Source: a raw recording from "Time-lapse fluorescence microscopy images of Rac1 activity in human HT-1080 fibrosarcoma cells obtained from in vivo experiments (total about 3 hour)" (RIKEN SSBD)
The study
The authors image Rho GTPase activity and cell shape in human HT-1080 fibrosarcoma cells during random migration in culture. The archive holds two recordings, one with a Rac1 and one with a Cdc42 FRET biosensor, in different cells and with separate ratio scales.

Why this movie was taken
It is the Rac1 recording, with no drug or stimulus recorded. Sensor type (Raichu), collagen-coated glass and widefield imaging are inferred. Three panels show the same field, 147 µm wide (0.49 µm per pixel). Left: phase contrast. Middle: YFP emission in grey (inferred FRET channel), mainly reflecting sensor amount, not activity. Right: YFP/CFP ratio, from blue (2.48 or less, lower Rac1 activity) to red (3.34 or more, higher), black where fluorescence is weak. There are 91 frames, one every 2 min, 0 to 180 min; time since plating is unknown. Both channels were smoothed before the ratio was computed; there is no bleaching or bleed-through correction. The ratio is relative and unreliable at dim edges, thin fibres and specks; cells with little or no sensor do not show in it. Phase contrast is overexposed in frame 75 (148 min), an artefact.

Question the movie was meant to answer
How is Rac1 activity distributed in the cell over time, and does it relate to changes in cell shape and position?

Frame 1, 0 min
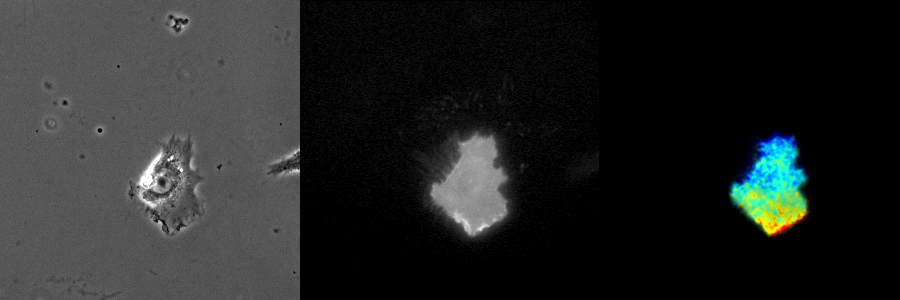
This HT-1080 fibrosarcoma cell crawls by pushing a thin, actin-rich lamellipodium forward, gripping the substrate and pulling its rear along. Rac1 is a membrane-associated switch: GEFs load it with GTP, GAPs turn it off. From other work, active Rac1 drives branched actin assembly through WAVE and Arp2/3, and adhesion and actin can feed back to sustain it. The biosensor reports the local balance of GEF and GAP activity, so the movie asks whether that pattern tracks, precedes or follows changes in shape and position.

The cell is already polarised. Rac1 activity grades along its roughly 50 µm length, highest in a narrow band at one broad margin and lowest at the opposite, jagged end. The sensor is itself brighter along part of the active margin, where phase contrast shows dark, fold-like structures, probably ruffles that stack membrane. The ratio should largely cancel that extra thickness, and the gradient spans the whole body, so a real activity difference is likely. Beyond the low-Rac1 end, faint sensor-bearing fibres and specks look like membrane left by a retracting tail, which suggests recent travel toward the high-Rac1 side. One frame cannot show movement, so that direction is a prediction. A neighbour at the field edge carries little sensor.

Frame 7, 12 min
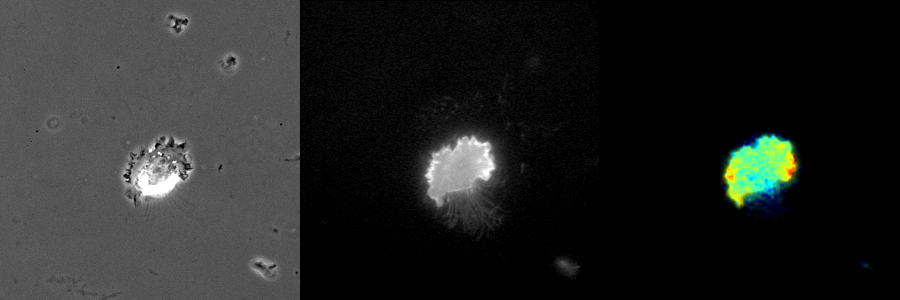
The cell reversed its polarity within 12 minutes. Until 4 min it behaved as predicted: the high-Rac1 margin advanced about 6 µm while the low-Rac1 tail pulled in, leaving fresh retraction fibres. By 6 min, lobes were pushing out from the former tail and one side, and Rac1 activity there had risen to intermediate levels. The rise and the protrusion fall within the same 2-minute step, so their order is unresolved.

The old front is more informative. By 6 min its activity had dropped clearly while its edge had only just stopped advancing and lay within about 1.5 µm of its furthest point. By 8 min the edge had fallen further and drawn in about 7 µm, and by 10 min another 9 µm, leaving fibres. Rac1 loss there came with the stall and preceded the collapse. The cell now has a broad ruffled margin on the former tail side, with the highest activity at its two flanks and the lowest at the new rear.

Probably the two fronts competed for limited GEFs or actin regulators, while RhoA–myosin contraction pulled in the loser; neither is measured here.

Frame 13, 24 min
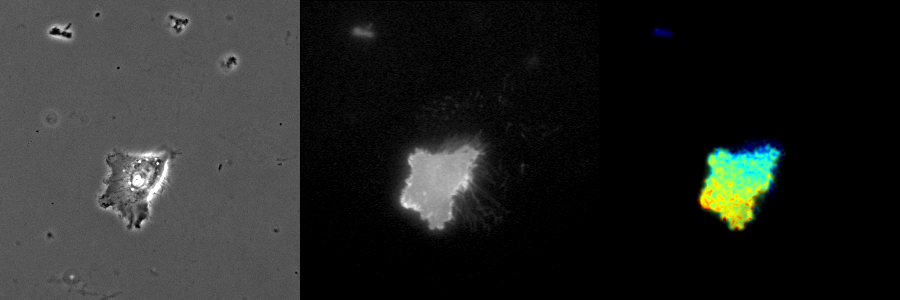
The cell resolved a contest between the two high-Rac1 flanks of its new front and turned toward the winner. Both flanks were active until 14 min. By 16 min one still had high Rac1 activity and was pushing out a lobe, while the other had fallen to intermediate. The high-activity zone then widened from a marginal strip to much of the leading third of the cell. The sensor became more evenly bright as the ruffles flattened, so added thickness is unlikely to explain the high ratio.

The losing side repeated the earlier sequence: its activity fell at 16–18 min while it was still spread, its edge drew into a corner by 20 min, and by 22–24 min its lowest-activity margin was withdrawing and leaving fibres. Winner-take-all competition with myosin contraction at the loser remains a probable explanation. However, a drifting object passed the losing flank at 16 min, just as activity dropped, so a contact effect cannot be excluded.

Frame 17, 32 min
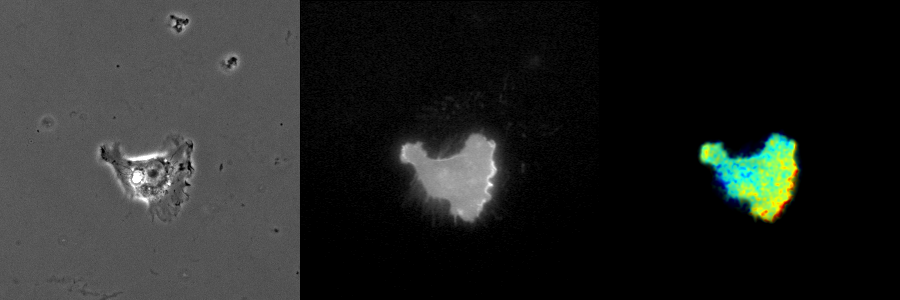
The cell reversed again, turning its newly formed rear into the front, but protrusion led peak Rac1 activity this time. At 26 min the upper end of the withdrawing side pushed out a lobe while its Rac1 was still low to intermediate. By 28 min that whole side was spreading over its own retraction fibres with activity rising, and by 30–32 min the highest ratio lined its ruffled edge. Another regulator, such as Cdc42, or release of tension may have started this protrusion, with Rac1 then reinforcing it through actin and adhesion feedback.

The old front repeated its earlier sequence. By 28 min, while still spread, it no longer stood above the rest of the cell. By 30 min it had fallen to intermediate activity and drawn in about 6 µm, and it withdrew a further 7–8 µm by 32 min as its Rac1 became low, leaving fibres. One corner escaped for a time: a small lobe there rose to fairly high Rac1 at 28–30 min before slipping back to intermediate. Body-wide ratio also rose by 28 min and fell again by 32 min, so the spatial pattern is safer than absolute values. No object visibly touched the cell, so contact seems unnecessary for switching.

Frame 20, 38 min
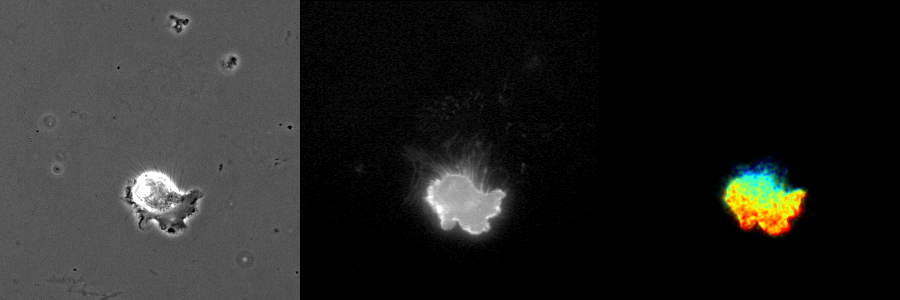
The cell reoriented its front toward the lower end and then snapped its rear in. By 34 min the high-Rac1 zone had left the upper part of the ruffled side and filled the lower lobe, which advanced about 4 µm. The abandoned margin was still spread but turning scalloped. By 36 min both upper corners had fallen to low activity and drawn into anchored spikes. The small intermediate-Rac1 lobe narrowed within the same step, so its order is unresolved.

The main retraction came between 36 and 38 min, after that drop: the corners moved some 15–20 µm, leaving long fibres, while the cell body became compact and phase-bright, as if thicker. Stored tension, probably myosin-driven, most likely broke the weakened rear adhesions.

Rac1 activity then rose across the front and along the left flank, which bulged outward. The leading tip gained little after 34 min, so high Rac1 activity does not guarantee net advance. Tension release may have boosted Rac1, but the cell's shape change complicates reading absolute ratios.

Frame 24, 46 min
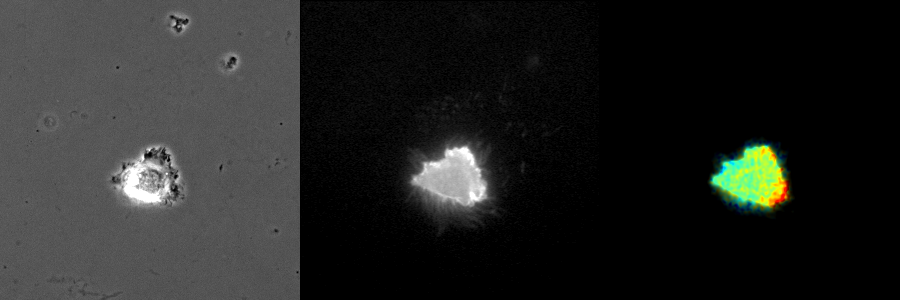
The cell cycled through several short-lived fronts and stayed compact, gaining little net distance. By 40 min the lower front's right lobe had lost its peak Rac1 activity while still largely spread, and it withdrew by 42 min, leaving fibres: again, loss preceded collapse. The surviving high-Rac1 lobe advanced about 4 µm, but by 44 min it had narrowed into a low-activity tail with its tip anchored, and by 46 min that tail had pulled in roughly 15 µm. Its fall and narrowing share one step, so their order is unresolved.

Meanwhile the low-Rac1 rear became a front again. It ruffled outward by 42 min at intermediate to fairly high activity, and peak Rac1 lined its right margin by 44 min, then concentrated in the lower right corner, which spread back over recent fibres. A small left lobe was briefly active, then lost.

Such rapid switching suggests locally excitable Rac1–actin feedback with delayed inhibition, probably without adhesions stable enough to fix an axis.

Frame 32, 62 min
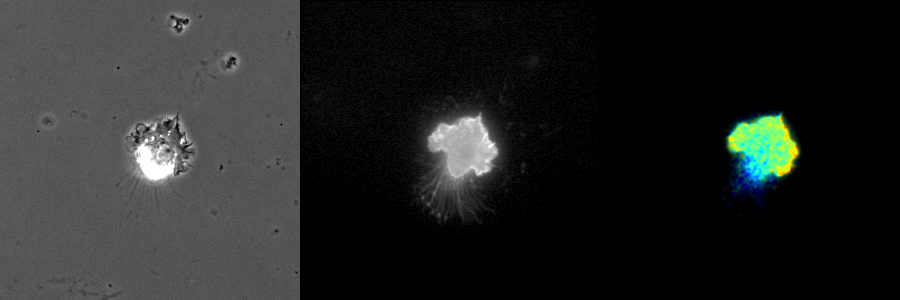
The cell built a strong lower front and then abandoned it within minutes, completing another reversal. After the left tail pulled in by 48 min, the high-Rac1 corner widened by 52 min into a ruffled front roughly 30 µm across. Its leading edge meanwhile advanced about 6–7 µm, and about 4 µm more by 56 min. High Rac1 activity thus accompanied both widening and a modest advance.

Activity then shifted to the left part of this front. The right part had fallen to intermediate by 54 min while still spread, and withdrew by 56 min: loss again preceded collapse. The leading tip on the left did the same. By 58 min it had dropped to intermediate while its edge had stalled within about 1 µm of its furthest point, leaving only a patch of high Rac1 on the left flank. It then withdrew about 11 µm by 60 min. By 62 min the phase-bright rear had pulled in further, leaving long fibres, probably through myosin contraction.

Meanwhile, the narrow upper end pushed out small lobes by 56 min at low to intermediate Rac1, then spread as its interior, and not just its edge, rose in activity by 60 min. As at 26 min, protrusion began before strong Rac1 activity, suggesting reinforcement rather than initiation.

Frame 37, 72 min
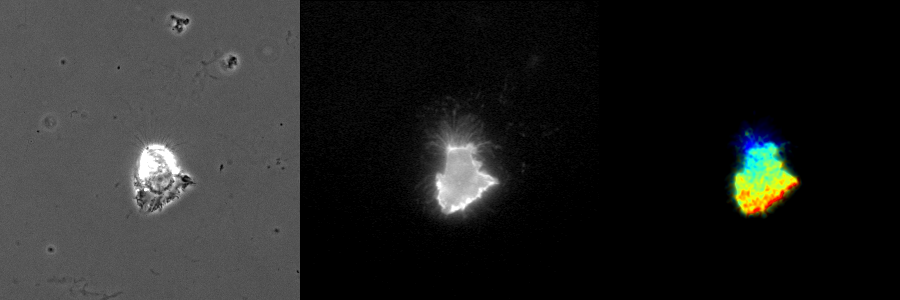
The cell reversed again, dismantling its upper front while its old rear became the leading end. The upper front crept forward slightly until 66 min, by which time its activity had dropped to low-to-intermediate. It fell further by 68 min while still broad and stationary. It narrowed by 70 min, now at low Rac1, then its tip snapped in about 17 µm by 72 min, leaving fibres: loss accompanied the stall and again preceded collapse. The small side lobes are less clear, since each lost activity and withdrew within one step.

At the old rear, a distinct lobe emerged over its retraction fibres at 66 min with intermediate activity. The ratio had edged up by 64 min, but in a dim, fibre-rich margin, so which came first is unresolved. Peak activity became extensive as the lobe advanced about 7 µm by 68 min. Rac1 then kept rising while the advance slowed to about 4 µm and then 1–2 µm per step and the front widened. This fits Rac1 sustaining protrusion rather than setting its speed. The two fronts coexisted briefly, consistent with competition, and myosin probably drove the final recoil.

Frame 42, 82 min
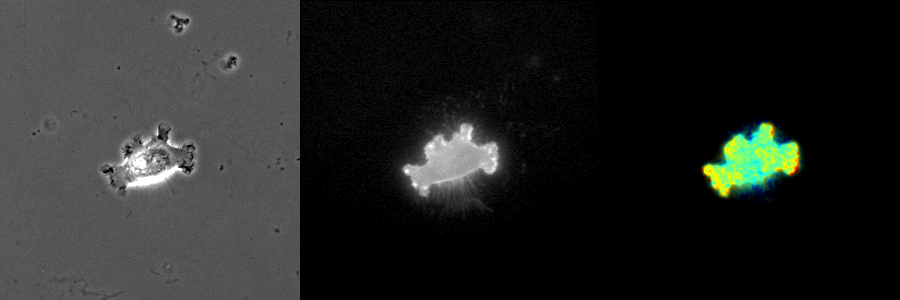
The cell gave up its single dominant front and broke into several smaller ones, reversing its axis without yet choosing a direction. The lower front's Rac1 peak shrank by 76 min and had fallen to intermediate by 78 min. Its tip was still extended, though the front had narrowed, and it withdrew roughly 12 µm by 80 min, leaving fibres: again, loss preceded collapse. The right corner thinned to a spike as its activity fell, so their order there is unresolved.

Meanwhile, small flank lobes emerged by 74–76 min with fairly high activity, and the left one held the strongest Rac1 in the cell by 80 min. The former rear pushed an upper lobe over its old fibres by 78 min. Its interior stayed at an unchanged intermediate level through 82 min; the thin high line along one side is not good evidence of activation, because resting edges facing that way also read high. This lobe therefore grew without a clear rise in Rac1.

By 82 min the left, upper and right lobes coexist, with modest peaks at the left and right ones. Competition therefore need not produce an immediate winner; the weaker, dispersed Rac1 may leave no lobe able to suppress the others. The smooth, phase-bright lower margin is probably a myosin-tensioned new rear.

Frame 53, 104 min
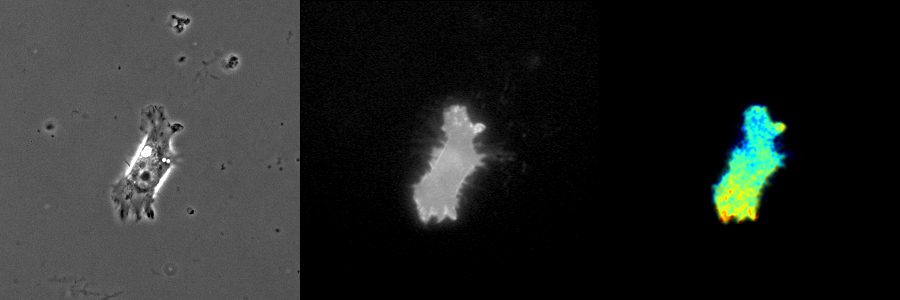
The cell resolved its multi-lobed state into one long axis, and the winning front grew from the smooth margin I had called the new rear, so that rear state was only temporary. First the existing left arm failed: its Rac1 dropped sharply by 84 min while it had drawn in only about 2 µm, and it recoiled another 6–7 µm by 86 min. A new left arm spread in its place by 88 min.

By 88–90 min the smooth margin had pushed out a lobe with intermediate to fairly high Rac1 activity. Its peak strengthened by 92 min, as expected if Rac1 reinforces a protrusion already under way, and the lobe advanced about 10 µm more by 100 min.

The rivals lost in turn. The new left arm fell to intermediate activity by 92 min while still spread, then withdrew by 96 min. The right arm still had peak Rac1 at 92 min. By 94 min it had weakened and thinned together, though still fully extended; it was a low-activity spike by 96 min and had recoiled by 98 min, probably under myosin tension. Because two strong peaks coexisted at 92 min, weak Rac1 alone cannot explain the delayed winner.

By 104 min the winning front's peak has shrunk to its corners, its edge is scalloped and its advance has slowed, perhaps an early sign of weakening. The upper end remains spread at low-to-intermediate Rac1.

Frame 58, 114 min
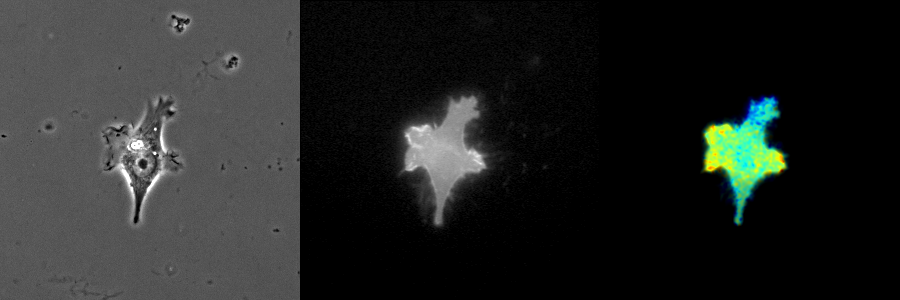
The cell abandoned its long axis and built two opposing fronts across its middle. The weakening I suspected at 104 min was real. The lower front was still strongly active at 106 min, but had mostly faded to fairly high or intermediate Rac1 by 108 min while still two-pronged. It collapsed into a narrow tail by 110 min, so partial loss preceded narrowing. The tip stayed anchored, probably holding the tail under tension; its brief high ratio at 110 min lies on a thin edge and is unreliable.

The left flank pushed out a lobe by 106 min at intermediate to fairly high Rac1. It peaked by 110 min and had roughly doubled in width by 114 min, while a second left lobe below it lost activity by 110 min, then withdrew. The right margin was low in Rac1 at 108 min and bulged by 110 min with fairly high activity already inside the bulge, which then enlarged at a steady level. Activation and protrusion there share one step, so neither can be said to lead.

The upper end ruffled at 108–110 min with mostly low Rac1, so ruffling alone does not raise the ratio. Now low and jagged but still extended, it is a candidate for retraction.

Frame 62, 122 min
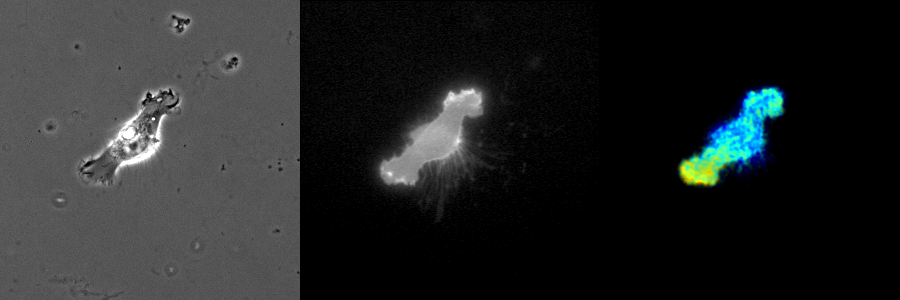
The cell resolved its two opposing fronts into one diagonal axis, with the strongest Rac1 activity at the lower left end. The anchored tail released first, recoiling about 25 µm by 116 min and leaving fibres and a taut, phase-bright margin, probably under myosin tension. Both fronts kept strong Rac1 peaks until 118 min, so the release did not itself pick a winner.

On the left flank, the upper part faded by 118–120 min while still spread, then withdrew by 122 min: again, loss preceded collapse. The right front lost its peak and split into a spike and stub in one step by 120 min, so their order is unresolved, then recoiled roughly 17 µm. The lower left lobe advanced steadily, about 12 µm in all since 114 min. Its step lengthened from roughly 2 to 4 µm as the other fronts failed, although its Rac1 rose only slightly, to a peak at 120 min.

My retraction candidate, the upper end, narrowed by 118 min, then spread and ruffled again at low-to-intermediate Rac1, so low activity does not guarantee collapse. Ratio across the body also fell by 122 min, making the spatial pattern the safer reading.

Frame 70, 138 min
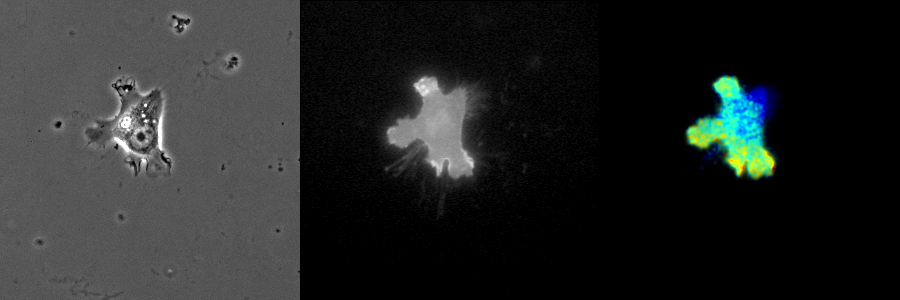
The cell abandoned its diagonal axis, losing first one end and then the other, and now has several competing fronts. The lower left end still had strong Rac1 at 124 min. By 126 min its activity had dropped to intermediate while it remained extended, within about 1 µm of its furthest point. By 128 min it had recoiled about 15 µm, leaving low-ratio fibres and a compact, phase-bright body: Rac1 loss preceded collapse. The recoil was probably myosin-driven.

Protrusion restarted quickly at this contracted end. A small left bulge with intermediate Rac1 at 128 min became a high-Rac1 lobe by 130 min. A small lower right projection appeared with fairly high activity at 130 min, dipped by 134 min, then recovered as it grew into a two-lobed front at 136–138 min.

The upper right end gained only a thin line of higher ratio along its outer edge at 126–130 min, on a side where resting edges also read high. Its interior was low to intermediate and fell from 130 to 134 min while the end was still spread. It was low and jagged by 136 min, and withdrew roughly 10 µm over 134–138 min: loss again preceded collapse. Meanwhile, a neighbouring upper left lobe grew from a small bump, so Rac1 control is local even within one end.

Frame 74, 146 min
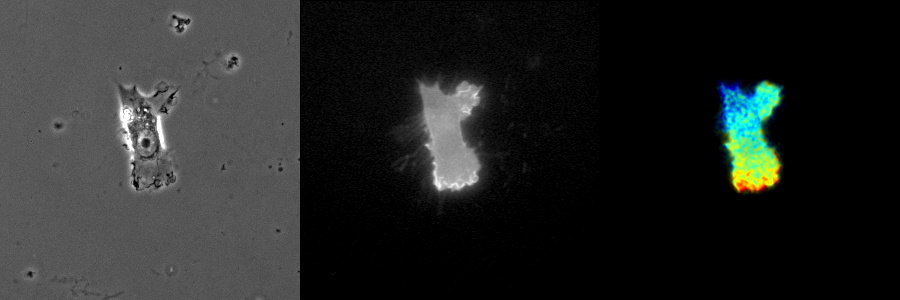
The cell resolved its competing fronts into one long axis, with strong Rac1 activity at the lower front and low activity at the upper left. The front's two lobes merged into a continuous ruffled margin as the cleft between them filled. The front advanced about 7 µm, mostly between 140 and 144 min, while its edge peak strengthened and widened. It then stalled at 146 min with Rac1 still high, so activity again marks a sustained front better than its speed.

The rivals weakened in turn. The upper left lobe fell to low-to-intermediate Rac1 by 140 min while still spread, then became jagged by 142 min and partly withdrew by 146 min: loss preceded collapse. The left lobe narrowed and lost activity together by 142 min, then was absorbed into a taut, phase-bright flank by 144 min, probably under myosin tension.

Yet the recently withdrawn, low-Rac1 upper right end grew a new lobe by 144 min, at mostly intermediate activity. Dominance at the lower front therefore does not block protrusion elsewhere.

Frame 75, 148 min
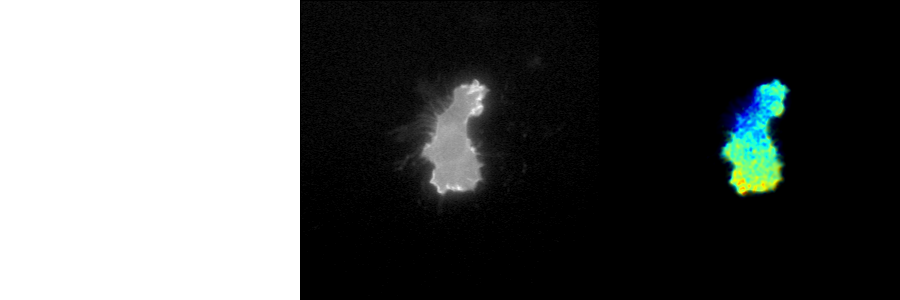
The cell finished dismantling its upper left end while the lower front began to lose Rac1 activity. The upper left lobe, already low and jagged, recoiled roughly 15 µm in one step, leaving sensor-bearing fibres and a slanted margin with the lowest ratio in the cell. This completes the sequence that began with its Rac1 loss by 140 min. Probably myosin tension broke its weakened adhesions, though overexposed phase contrast hides any change in thickness here.

The neighbouring upper right lobe survived at low-to-intermediate Rac1, with a ruffled, sensor-bright tip. Retraction was therefore local within one end, and low activity alone did not decide which lobe would collapse.

At the lower front, the broad Rac1 peak shrank to small patches, mainly at the left corner, yet the margin stayed spread and moved little. By earlier precedent it may be about to withdraw, but one step cannot show that. The left flank also bulged slightly at intermediate Rac1, possibly a new lobe.

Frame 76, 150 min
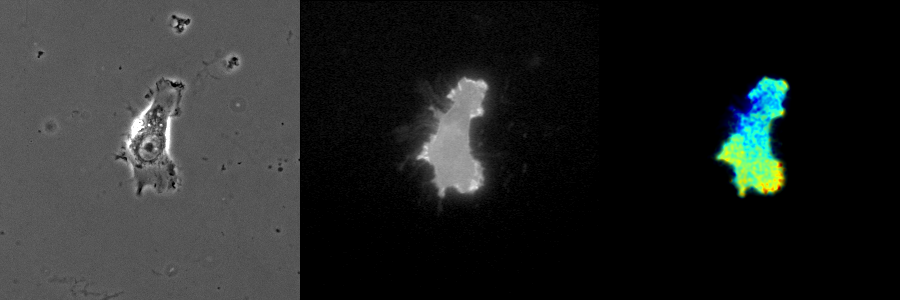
The cell is shifting its lower front to the right rather than abandoning it, while a second front develops on the left flank. The strongest Rac1 activity moved from the front's left corner to its right corner, where dark ruffles and brighter sensor now line the margin. That corner advanced only a micrometre or two. The left corner lost its peak and drew in by a few micrometres to leave a narrow spike, with a scallop beside it; loss and withdrawal share this step, so their order is unresolved. The wholesale withdrawal I suspected at 148 min has therefore not happened.

The left-flank bulge, intermediate in Rac1 at 148 min, is now a ruffled lobe about 3 µm farther out with fairly high activity, again consistent with reinforcement of a protrusion already under way.

The upper end remains spread and ruffled despite mostly low Rac1, with only small edge patches higher. The phase-bright flanks of the narrow midbody are probably under myosin tension.

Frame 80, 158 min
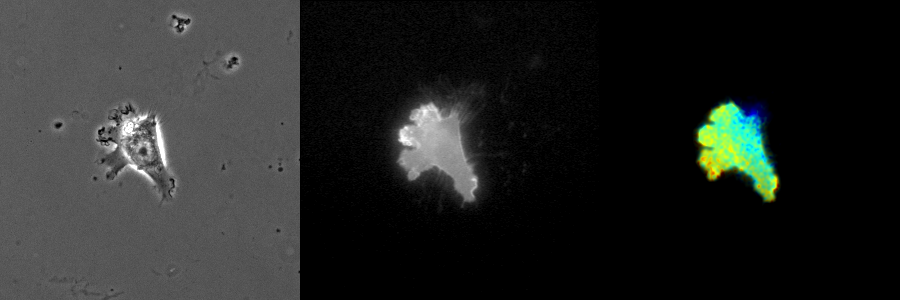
The cell turned its axis toward the left flank, building a broad front there while the other two ends shrank. The left lobe reached peak Rac1 by 152 min as it advanced about 5 µm. It then widened to a three-lobed front more than 30 µm across, with only a few micrometres more advance. A small lobe above it spread over old retraction fibres by 152 min at low-to-intermediate Rac1 and merged into the fairly high-Rac1 front by 156 min, again suggesting reinforcement.

The upper end became lower in Rac1 and jagged by 154 min, then withdrew roughly 16 µm by 158 min, leaving fibres and a taut, phase-bright right margin, probably under myosin tension. The lower front's rightward shift was brief: by 154 min it had narrowed and kept peak Rac1 only at its tip, order unresolved. It remains anchored at a fairly high, fairly even activity.

The sensor-bright, folded upper lobes now have less Rac1 activity than the dimmer lower-left lobe, so stacked membrane does not explain the peaks.

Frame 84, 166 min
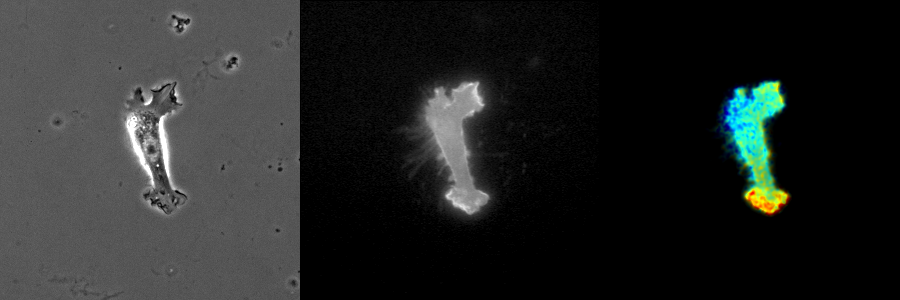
The cell abandoned its broad left front within minutes and rebuilt its long axis around the anchored lower end. The left front's middle lobe fell to low-to-intermediate Rac1 by 160 min while still extended, then withdrew by 162 min: again, loss preceded collapse. The lower left lobe kept fairly high activity until 160 min, then became a spike of mostly intermediate Rac1 in one step, order unresolved. It recoiled nearly 20 µm by 164 min, leaving fibres and a taut, low-Rac1 flank, probably under myosin tension.

The lower tip's edge peak had strengthened by 160 min, before most of its spreading. It then roughly doubled in width and advanced about 6 µm, with high Rac1 across it by 166 min. Activity here therefore preceded widening, unlike many earlier fronts.

By contrast, the withdrawn upper right end regrew about 14 µm, initially at low Rac1, reaching intermediate activity with edge patches only by 166 min. Protrusion can therefore begin by either route, perhaps using Cdc42 in the low-Rac1 case.

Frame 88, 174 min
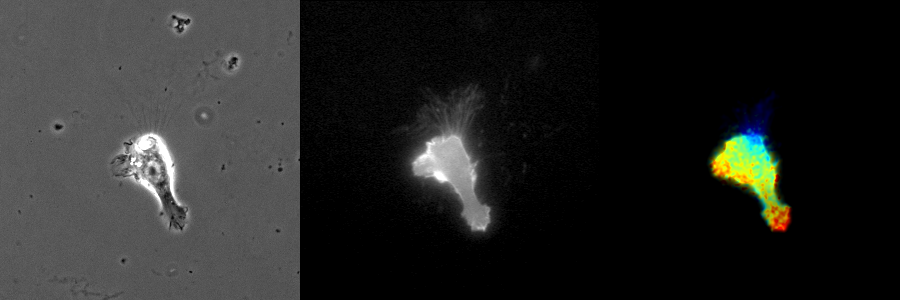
The cell lost its upper front and replaced it with a left-flank front, shortening around a persistent high-Rac1 lower tip. The upper end, which had regrown with little Rac1, spread further at 168 min but never gained a strong peak. By 170 min its activity had dropped to low while it was still extended. It then recoiled about 25 µm by 174 min, leaving low-ratio fibres and a rounded, phase-bright rear: again, loss preceded collapse. Protrusion without strong Rac1 may be poorly sustained, and myosin probably drove the recoil.

On the left flank, a small bulge at intermediate Rac1 at 168 min became fairly high by 170 min and gained a broad peak by 172 min. Its largest outward step, about 6 µm, came after that, consistent with reinforcement.

The lower tip narrowed by roughly a third yet advanced about 8 µm with high Rac1, so activity need not mean widening. The ratio also rose across the shortened body at 172–174 min, perhaps after tension release, but the cell's rounding makes absolute values uncertain.

